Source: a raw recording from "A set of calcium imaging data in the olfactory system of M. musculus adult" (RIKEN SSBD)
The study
In vivo two-photon GCaMP imaging of sensory neuron cell bodies, their axon terminals in olfactory bulb glomeruli, and mitral/tufted cells, comparing activity during nasal airflow and during odors at several dilutions. The collection has many recordings; this one was not chosen for what it shows and may be uneventful.

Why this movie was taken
It is one guaiacol recording (1:1000, inferred from the label) in a living, tracheotomized mouse under artificial sniffing, one cycle per 0.6 s (inferred). GCaMP3 (brighter when calcium rises) is in mitral/tufted cells, inferred to be dendrites in glomeruli. Both panels show the same 414 x 24 µm strip, 0.66 µm per pixel. Top: fluorescence (gray). Bottom: dF/F against the mean of 48-53 s, blurred 4 µm: black no change, red +30%, yellow +80%, white +150% or more, blue -25%, cyan -50%. Frames are 0.109 s apart, each the mean of 3 scans, covering 48.0-75.8 s of an 81 s recording. Odor lasts 12 s; onset near 55 s is inferred, not recorded. There is no breathing trace and no motion or bleaching correction; detector offset is not subtracted.

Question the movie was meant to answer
Does fluorescence change around the odor exposure, where in the strip, in which direction, and with what time course, including any relation to the sniff cycle?

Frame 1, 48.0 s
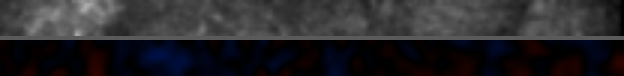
The strip probably crosses several glomeruli, where mitral and tufted cells extend apical dendritic tufts to collect input from olfactory sensory axons. In the mouse, axons carrying the same odorant receptor converge on the same glomeruli. They release glutamate onto the tufts, while periglomerular and short-axon cells inhibit both the axons and the dendrites. Calcium entering through glutamate receptors and voltage-gated channels brightens GCaMP3, so its signal follows dendritic excitation with a lag; a fall below baseline could mean that inhibition has cut ongoing activity. Each artificial sniff can also excite sensory neurons mechanically, so these dendrites may be active before any odor. Guaiacol will test which glomeruli add an odor response to that drive, and whether others are suppressed.

At this moment, before the inferred odor onset, the tufts are near their baseline calcium. GCaMP3 fluorescence is strongest in a territory roughly 70 µm wide near one end, and dimmer patches separated by darker gaps fit neighboring glomeruli, though the narrow strip cannot outline them. The bright territory may simply hold more dendrite or indicator, since the dF/F map shows only weak, scattered rises and falls that do not follow these territories. That looks mostly like noise, and one frame cannot reveal sniff-locked activity.

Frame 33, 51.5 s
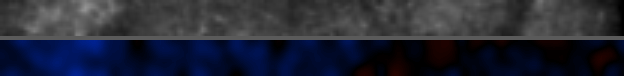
Before the inferred odor onset, mitral/tufted dendrites across roughly the first 240 µm of the strip, including the bright territory, already pulse together about every 0.6 s. The calcium in the bright territory rises to about +8-11% and falls to about -8-11% around its mean in each of six cycles from 48.1 to 51.3 s, and its dimmer neighbors follow with swings of about 6%. The low at 51.5 s is one more trough, so it does not mean the tufts are being suppressed.

The period matches the inferred artificial sniff. In the absence of odor, rhythmic airflow is thought to drive sensory axons partly by mechanosensation, and mitral and tufted cells lock to it (PMC7378796), so these glomeruli probably receive airflow-driven glutamate release each cycle, although no airflow trace confirms it.

The dendrites beyond about 240 µm show almost no such rhythm, under 2%. The dendritic pattern stays in place, so tissue movement is an unlikely source of the pulsing. The bright territory and its neighbors are therefore airflow-sensitive, and the far dendrites are hardly so.

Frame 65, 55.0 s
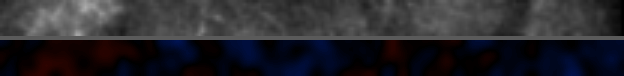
Mitral/tufted dendrites in the airflow-driven zone keep their 0.6 s rhythm through six more cycles, and then the cycle is interrupted at about the inferred odor onset. Calcium in the bright territory peaks near +6-10% at 51.7, 52.4, 52.9, 53.6, 54.1 and 54.8 s, with troughs of about -8 to -11% between. The neighbors follow in step but more weakly, and the far dendrites stay nearly flat.

After the 54.8 s peak the bright territory starts to fall as usual, but by 55.0 s it has turned up to about +3%, at a phase where the five preceding regular cycles I can align put it near -8%. Its neighbors sit only slightly above their expected level, and the far end is slightly below its mean, so the change is local and does not look like a global brightness shift.

Excitation has probably been added ahead of the next airflow-driven rise, which would fit guaiacol reaching the sensory neurons. The departure is one frame long and modest, so growth over the next moments must confirm it.

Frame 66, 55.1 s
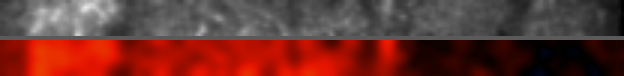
Mitral/tufted dendrites across roughly the first 265 µm of the strip are excited almost together, their calcium jumping within a single 0.11 s frame. GCaMP3 in the bright territory goes from slightly above its mean to about 30-35% above it, while the adjoining dendrites go from near their mean to roughly 20-25% above. Because the uncorrected detector offset shrinks dF/F most where tissue is dim, the two regions may differ less than this. The dendrites beyond stay within about 5% of their mean, and this sharp boundary, with the dendritic pattern in place, argues against movement or a global brightness change.

The slight rise at 55.0 s now looks like the leading edge of this event. Probably one inhalation triggered synchronized glutamate release in several glomeruli, with guaiacol adding to the airflow drive. The responding zone largely matches the one that pulsed before odor, but this rise is already about three times the largest airflow-driven peak and comes where the rhythm should be at its trough, so airflow alone is an unlikely explanation. The dendrites that have not yet responded may belong to glomeruli that are less sensitive to guaiacol or are recruited later.

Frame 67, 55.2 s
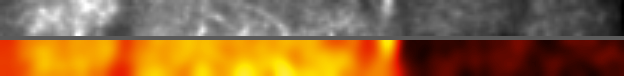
Excitation of the mitral/tufted dendrites is still building: in another 0.11 s, GCaMP3 roughly doubles its rise in the bright territory, to about 60-65% above the mean. The adjoining dendrites climb faster, from about 20-25% to about 65-70%, so they have caught up or slightly passed it. Their sensory axons may fire a little later or more strongly, though calcium buffering and indicator level also shape this timing.

Narrow bands of weaker response, about 80 and 245 µm along, now divide the active zone, and the first coincides with a dark gap in the tissue. This supports two or three separate glomeruli excited in the same inhalation. Beyond about 265 µm, dendrites gain only some 5-10%, from weak input or light scattered from active neighbors.

The response now far exceeds every airflow-driven peak seen before odor, so guaiacol has probably joined the airflow drive. The still-rising calcium fits a burst within one sniff; its decay and recurrence remain to be seen.

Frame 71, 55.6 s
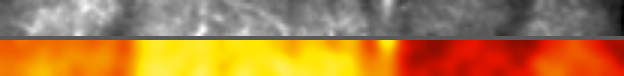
The first odor-driven sniff response peaks and recedes in the early glomeruli while a late group is only beginning to respond. In the bright territory, mitral/tufted dendrites peak near +80% at 55.3-55.4 s and fall to about +57% by 55.6 s. The adjoining dendrites reach about +100% and fall to about +84%, with the sharp border about 85-90 µm along supporting separate glomeruli. This peak arrives close to when the airflow rhythm would have peaked, so the fall is probably the ordinary end of one sniff's glutamate release, perhaps hastened by periglomerular inhibition.

Beyond a dark gap near 340-345 µm, a third group climbs gradually from under +10% to about +43% and is still rising, while the dendrites just before the gap reach only about +25%. The far dendrites strengthen while their neighbors decline, so scattered light cannot explain their response: they are late. Their axons may be recruited more slowly, or slower mitral cells may dominate there. Slight tissue movement near the gap could distort its edges, but hardly the whole sequence.

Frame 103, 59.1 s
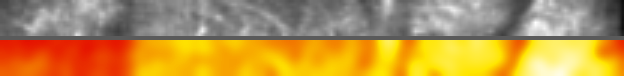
Early glomeruli respond most on the second sniff and then weaken sniff by sniff, while late ones build to their maximum. Mitral/tufted calcium in the neighbors reaches about +123% and in the bright territory about +93% at 55.8-56.0 s, above their first peaks. It keeps pulsing about every 0.6 s, and by 58.9-59.1 s the bright territory swings between about +35% and +65% and its neighbors between +60% and +97%.

Beyond the gap near 345 µm, calcium climbs to about +104% by 56.2 s and peaks near +130% around 57.4-58.0 s, then eases to about +116%. Dendrites just before the gap climb in steps, near +45-50% at 56.2-56.3 s and +78% at 56.8 s, before fluctuating between about +65% and +92%. These steps come roughly 0.3 s after the early peaks, so each sniff excites the late dendrites about half a cycle out of phase.

Excitation of the late group probably accumulates over successive sniffs, as odor reaches its sensory neurons slowly or mitral cells sum repeated input. Sensory adaptation or inhibition may trim the early glomeruli, while opposite trends rule out bleaching as the main cause.

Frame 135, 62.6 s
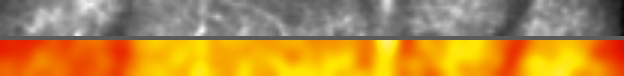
All the glomeruli pulse with the sniff while their guaiacol response weakens, and the late-recruited one beyond the gap weakens most. Averaged over two sniffs, its mitral/tufted calcium falls from about +105% at 59.5 s to +75% by 62.5 s, while the dendritic pattern stays in place. Dendrites just before the gap ease only from about +78% to +74%. The early glomeruli decline moderately, from about +49% to +43% in the bright territory and from +74% to +62% in its neighbors. These unequal losses are hard to explain by uniform bleaching. Sensory adaptation, which accounted for glomerular habituation after prolonged odor in anesthetized mice (PMC4585128), or presynaptic inhibition could reduce input glomerulus by glomerulus; the calcium signal cannot tell them apart.

Within each 0.6 s cycle the bright territory still swings between about +25-30% and +60%, and its neighbors between about +45-55% and +80-90%. Both late groups rise by some 10-25% when the early ones dip and fall as they peak. Early and late glomeruli are therefore driven at opposite sniff phases, assuming this rhythm is the artificial sniff.

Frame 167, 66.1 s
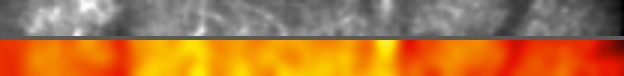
Guaiacol excitation wanes in every glomerulus, somewhat faster in the late ones, while the sniff rhythm continues. Averaged over two sniffs from 62.5 to 65.5 s, mitral/tufted calcium beyond the gap falls from about +76% to +54% and just before it from +74% to +57%. The neighbors fall from about +62% to +50% and the bright territory from +43% to +36%, so the early glomeruli are also losing excitation, only more gently.

At 66.1 s the late group looks especially weak, near +40% beyond the gap, because it is at its trough while the bright territory and its neighbors are at peaks of about +53% and +66%. A few frames earlier, at 65.8-65.9 s, these were at troughs near +20-25% and +35-40%, and the late dendrites stood at about +60-67%. The border near 265 µm is sharp when the two sides are caught at opposite phases.

The common slow decline fits sensory adaptation, with some bleaching possible. The alternation is too fast for either and probably reflects different delays from inhalation to excitation, or inhibition of one group while the other is active.

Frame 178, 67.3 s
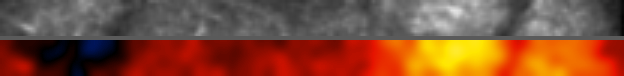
Mitral/tufted calcium swings in opposite directions in early and late glomeruli once more, and then the early rhythm fails. From 66.1 to 66.4 s the bright territory falls from about +53% to +19% and its neighbors from +66% to +34%, while dendrites just before the gap rise from +50% to +73% and those beyond it from +41% to +63%. By 66.7 s this has reversed. The 0.6 s period fits the sniff cycle, and the opposition probably reflects different delays from inhalation to excitation or inhibition passing between the groups.

Then the cycle breaks. The next early peak is due near 67.3 s, but the bright territory has sunk to its pre-odor mean and its neighbors to about +20%, while the late dendrites skip their expected dip and stay near +70% before the gap and +50% beyond it. Guaiacol delivery was expected to end near 67 s, so early glomeruli have probably lost odor drive first. A change in airflow at the valve switch could also remove one sniff, and inhibition could speed the fall.

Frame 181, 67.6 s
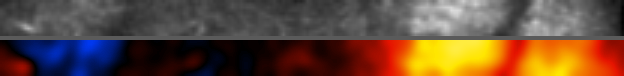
Early glomeruli keep losing calcium while late ones stay excited. In the bright territory, mitral/tufted GCaMP3 sinks frame by frame from about baseline to about 11% below the pre-odor mean, and the adjoining dendrites fall from about +20% to near baseline. Their expected early peak near 67.3 s did not appear, which strengthens the view that they have lost odor drive.

The bright territory's low is no deeper than the -8 to -11% troughs of its pre-odor airflow rhythm, and it comes when a trough is due. It therefore needs no extra inhibition: the dendrites have simply returned to their level between airflow-driven bursts, although inhibition could have hastened the fall. A neurite at the territory's outer edge stays about 20% above its mean, so one process there outlasts the others.

Dendrites before the far gap edge up to about +77% and those beyond to about +60%, without the dip expected on the sniff rhythm. GCaMP3 should start to decay within this time, so calcium entry probably continues there, from lingering odor, prolonged mitral firing or release from inhibition by the silenced early glomeruli.

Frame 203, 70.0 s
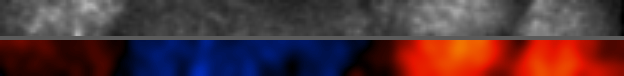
After the probable end of guaiacol, the bright territory regains its sniff rhythm within a few cycles, while the late dendrites hold and then relax. Mitral/tufted calcium in the bright territory makes a small peak of about +2% at 67.9 s, falls back to -12% at 68.3 s, then peaks at about +19%, +29% and +36% at 68.5, 69.1 and 69.7 s. These bursts keep the 0.6 s timing from before the break and already exceed the pre-odor peaks of about +10%, so residual guaiacol or raised excitability probably adds to airflow drive.

Its neighbors settle slightly below their pre-odor mean, between about -8% and 0%, pulsing weakly in step. Mild adaptation, inhibition or bleaching could account for that.

Dendrites before the far gap dip to +65% and climb again to about +78% at 68.2 s before falling to +38% by 70.0 s; those beyond it fall from about +60% to +33%. This outlasts typical GCaMP3 decay, so calcium entry continues after the early glomeruli fall silent. The bright neurite at the outer edge fades by 68.4 s. It appears the same way at odor end in another guaiacol recording of this field, which argues against a chance focus shift.

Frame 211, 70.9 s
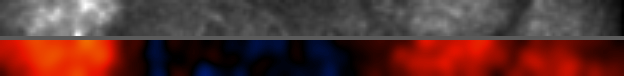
The bright territory completes two further sniff-driven bursts, each about as large as the one at 69.7 s. Mitral/tufted GCaMP3 climbs from about +6% at 70.0 s to +35% by 70.3 s, falls to +6-10% at 70.6-70.7 s and returns to about +37% by 70.9 s. The swing averages about +20%, above the pre-odor mean, and its height is nearly twice that seen before odor, so residual guaiacol or heightened excitability probably adds to airflow drive. The dendritic texture brightens in place, which makes movement an unlikely cause.

The neighbors follow the same phase only weakly, from about -8% to just below baseline. Their pulse is a little smaller than before odor, which fits sensory input that is mildly adapted or inhibited.

Late dendrites keep relaxing, from about +38% to +24% before the far gap and from +33% to +18% beyond it. Their decline is not smooth: it pauses, with a small rebound of a few percent, at 70.5-70.7 s when the early ones are low, and resumes as these rise. Slow loss of odor drive is probably combined with weak excitation at the opposite sniff phase.

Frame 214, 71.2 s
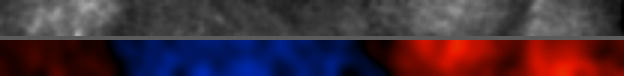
The bright territory's sniff-driven burst ends, and its mitral/tufted calcium falls in steps from about +37% at 70.9 s to +30%, +17% and +5% by 71.2 s. This low follows those at 70.0 and 70.6-70.7 s by the same 0.6 s, in keeping with sniff-locked input. The fall is quick for GCaMP3, but since the pre-odor reference contains airflow-driven calcium, true rest lies below 0%, leaving room for ordinary decay. The dendritic texture dims in place.

The neighbors sink in step, from just below baseline to about -10%, as far as the old early-zone border. They still receive weak sniff drive on a slightly lowered mean.

Dendrites before the far gap ease only from about +24% to +21%, while those beyond it rise from about +18% to +24-26%. This small opposite rise fits their earlier pattern of peaking about half a sniff after the early glomeruli, now superimposed on the slow loss of odor drive.

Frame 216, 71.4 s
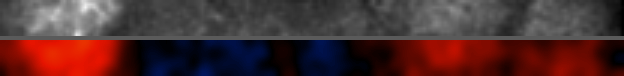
A new sniff re-excites the bright territory, with mitral/tufted calcium rising slowly and then fast, from about +5% at 71.2 s to +12% at 71.3 s and +29% by 71.4 s. This upstroke follows the 71.2 s trough as the previous ones followed theirs, so another burst is now under way on the 0.6 s rhythm. The accelerating rise fits sensory axons releasing glutamate in a near-synchronous volley after inhalation.

The neighbors rise in step but weakly, from about -10% to -3%, remaining just below their pre-odor mean, as expected if their input is still mildly adapted or inhibited.

The late dendrites fall meanwhile, from about +21% to +16% before the far gap and from +24% to +13% beyond it. The fall as the early glomeruli rise supports a sniff phase offset by about half a cycle, although slow odor clearance also pulls them down. The opposite trends argue against global dimming, and the tissue does not shift enough with the rhythm to explain them.

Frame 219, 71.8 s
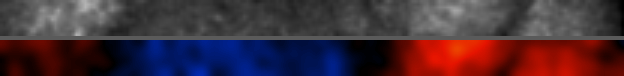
The sniff-driven burst in the bright territory peaks and collapses while the late glomeruli are re-excited, completing another opposite-phase cycle. Mitral/tufted calcium in the bright territory stands at about +29% in two successive frames at 71.4-71.5 s, then drops to +17% and about +5% by 71.8 s. That trough follows those at 70.0, 70.6-70.7 and 71.2 s on the same 0.6 s rhythm. With about 5.5 frames per cycle, the true maximum here probably falls between samples, so the lower peak need not mean weaker drive. The neighbors sink in step, from about -4% to -9%.

Late dendrites stay low through 71.5 s, then climb by 71.8 s to about +26% before the far gap and +20% beyond it, mostly in the last 0.11 s before the gap. This high comes one sniff after that at 71.2 s, so their excitation probably arrives about half a cycle after the early burst, superimposed on a slow decline. The texture of the late dendrites brightens in place, and movement is too small to account for the swing.

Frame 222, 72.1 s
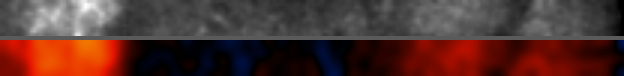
Another sniff-driven burst lifts the bright territory, as large as those at 70.3 and 70.9 s. Mitral/tufted calcium bottoms near +2% at 71.9 s, about one sniff after the 71.2 s trough, then jumps to +25% and to about +41% by 72.1 s. The drive is therefore not fading from sniff to sniff. The abrupt start again fits a near-synchronous volley from sensory axons, and the dendritic pattern brightens in place.

The neighbors rise in step from about -10% to just below baseline, a weak drive on a slightly lowered mean.

Late dendrites stay high through 71.9 s, near +23% on both sides of the far gap, then fall to about +17% before it and +13% beyond it as the early ones rise. This further opposite swing strengthens the case for excitation at a delayed sniff phase. An alternative is that each early burst recruits inhibition that briefly cuts the late dendrites; calcium alone does not separate delayed input from timed inhibition.

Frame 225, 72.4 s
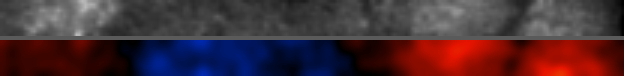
The burst in the bright territory runs down as the late glomeruli are re-excited, so the opposite-phase sniff cycle repeats. Mitral/tufted calcium in the bright territory falls from about +41% to +33%, +19% and +7% by 72.4 s, near the trough expected one sniff after 71.8-71.9 s. The neighbors sink in step, from just below baseline to about -7%.

Late dendrites are still low at 72.2 s, then climb to about +23% on both sides of the far gap, starting while the early calcium is already falling. That order fits excitation arriving later after each inhalation.

These highs are close to those at 71.2 and 71.8 s, but averaged over two sniffs the late dendrites have dropped from about +30-35% at 70 s to just under +20% at 72 s, so their decline has slowed without stopping. They still swing above their pre-odor mean, probably on residual odor or prolonged excitability plus airflow drive. Before odor they showed hardly any rhythm with the same airflow, so their present pulse probably depends on that lingering drive.

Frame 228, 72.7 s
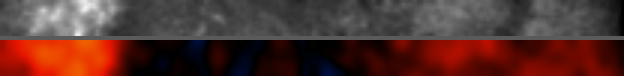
A new sniff-driven burst lifts the bright territory, showing that it is still excited reliably more than five seconds after guaiacol probably ended. Mitral/tufted calcium climbs from about +7% to +16% at 72.5 s, jumps to +37% by 72.6 s and then plateaus near +39%. The sharp middle step again fits a synchronous volley from sensory axons. The swing of about 30% from trough to peak compares with about 20% before odor, so airflow now drives these dendrites more strongly, or residual guaiacol assists it.

The neighbors rise in step but weakly: they remain near -7% at 72.5 s, reach about -3% at 72.6 s and arrive patchily at baseline by 72.7 s. Their small, noisy upstroke makes any real delay uncertain. Their mean remains slightly below the pre-odor level, so adaptation, inhibition or mild bleaching may persist.

Late dendrites decline more gradually, from about +23% to +16% before the far gap and to +14% beyond it, as indicator decay after a delayed burst would predict.

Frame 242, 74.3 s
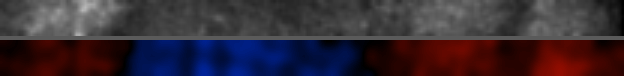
Sniff-driven excitation continues in the bright territory while the late glomeruli relax further. Mitral/tufted calcium in the bright territory falls from about +39% to +10% at 73.1 s and peaks again at +38% at 73.3 s and +37% at 73.9 s, with troughs near +6% at 73.6 s and +7% at 74.3 s. The even height and 0.6 s spacing show a steady drive, probably airflow on a glomerulus left more excitable or still exposed to traces of odor.

The neighbors pulse in step between about -8% and just above baseline. Their troughs have not lifted, so a small deficit persists; inhibition, adaptation or modest bleaching could maintain it.

Late dendrites still show small highs at the early troughs, but these shrink: before the far gap from about +15% at 73.1 s to +10% at 74.2 s, and beyond it from +21% to +15%. At 72.4 s both had reached about +23%. Their excitation is therefore still waning, as expected if residual odor drive clears slowly.

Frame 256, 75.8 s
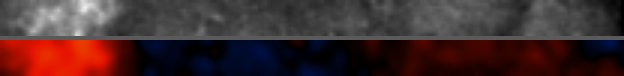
The bright territory keeps pulsing with the sniffs, while the late glomeruli come close to their pre-odor calcium. Mitral/tufted calcium in the bright territory rises from about +7% at 74.3 s to +40% at 74.5 s, is back near +7% at 74.8 s, and peaks again at about +34% at 75.0-75.1 s and +38% at 75.7 s. Airflow probably sustains these bursts almost nine seconds after guaiacol ended, but they remain close to twice the pre-odor size on a raised mean, so some odor trace or increased excitability apparently persists.

The neighbors still swing between about -10% and baseline, slightly below their pre-odor range; inhibition, adaptation or modest bleaching remain possible.

Late dendrites before the far gap sit near +10% and drift to about +6%. Those beyond it reach about +16% at 74.8 s, a smaller high at the early trough than before, and end near +5%. Their opposite-phase pulse is fading together with their elevated calcium, which supports a common dependence on residual odor drive.

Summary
The strip probably crosses several glomeruli, where sensory axons excite mitral/tufted dendrites, local inhibition shapes that input, and GCaMP3 reports the resulting calcium with a lag. Before odor, dendrites across the first 240 µm already pulse every 0.6 s, by about ±9% in the bright territory and ±6% in its neighbors, while those beyond hardly pulse. From 55.0 s the first 265 µm is excited almost together, strongest on the second sniff, near +93% in the bright territory and +123% in its neighbors at 55.8-56.0 s. Dendrites beyond are recruited more slowly, and those past the 345 µm gap reach about +130% near 57.5-58 s. All responses ride on the sniff rhythm and decline during odor, with late dendrites about half a cycle behind early ones.

At the expected odor end, early calcium collapses to the level of the pre-odor troughs, while late dendrites stay high for over a second and then relax over about eight seconds. The bright territory regains its rhythm from 67.9 s and soon bursts to +35-40%, while its neighbors swing weakly between about -10% and baseline. Different input timing, adaptation and inhibition probably explain these differences, but the movie does not separate them.

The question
Largely answered. Fluorescence rises at the inferred onset: early at 0-265 µm (first peak 55.3-55.4 s), later and more slowly beyond (to about 58 s). At the probable odor end (67-67.6 s) the early zones fall; the neighbors then stay slightly reduced and the late zone remains elevated. A 0.6 s cycle is present before, during and after odor. During odor its amplitude is about ±17-18% in the early zones and ±9% in the late zone, which lags by about 0.31 s; after odor it is about ±15% in the bright territory and ±4% in its neighbors. Three other guaiacol recordings of this field show the same sequence. Rhythmic lateral movement is small, mostly about 0.1 µm and under 0.5 µm even at the gap's edge, so it does not explain the swings. Without breathing and valve records, the link to sniffing and the exact odor latency are inferred; movement in depth is not measured directly.

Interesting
1. Early and late glomeruli alternate within a cycle. The late ones barely pulse before odor, so their rhythm depends on odor drive. They may receive delayed input, be dominated by mitral cells, which lock to sniffing differently from tufted cells (PMC7378796), or be inhibited by each early burst. Confidence in the alternation is high, as all four recordings show it; in its cause, low. Vary sniff rate, image sensory axons and dendrites together, and block inhibition: a fixed delay would change phase predictably.

2. Odor leaves unequal aftereffects. The bright territory's sniff pulse becomes about 1.8 times its pre-odor size on a mean raised by about 20%, while its neighbors' pulse shrinks on a mean lowered by about 4%. Residual odor or raised excitability could explain the first, and adaptation, inhibition or bleaching the second. The enlarged pulse recurs in all four recordings, so confidence in it is high; the neighbors' deficit is small. Repeat with clean-air trials and longer recovery, then block GABA-A and GABA-B receptors separately.

3. The rhythm breaks near 67 s. Early dendrites miss the peak due at 67.3 s and resume on the same timing with small, growing bursts, while dendrites before the gap rise to about +77%. All four recordings show this, which argues against a random missed sniff or focus shift. Loss of odor drive in early glomeruli may release late ones from inhibition, but an airflow change at the valve switch is not excluded. Record airflow and odor concentration, switch an odorless valve, and end the odor at different sniff phases.

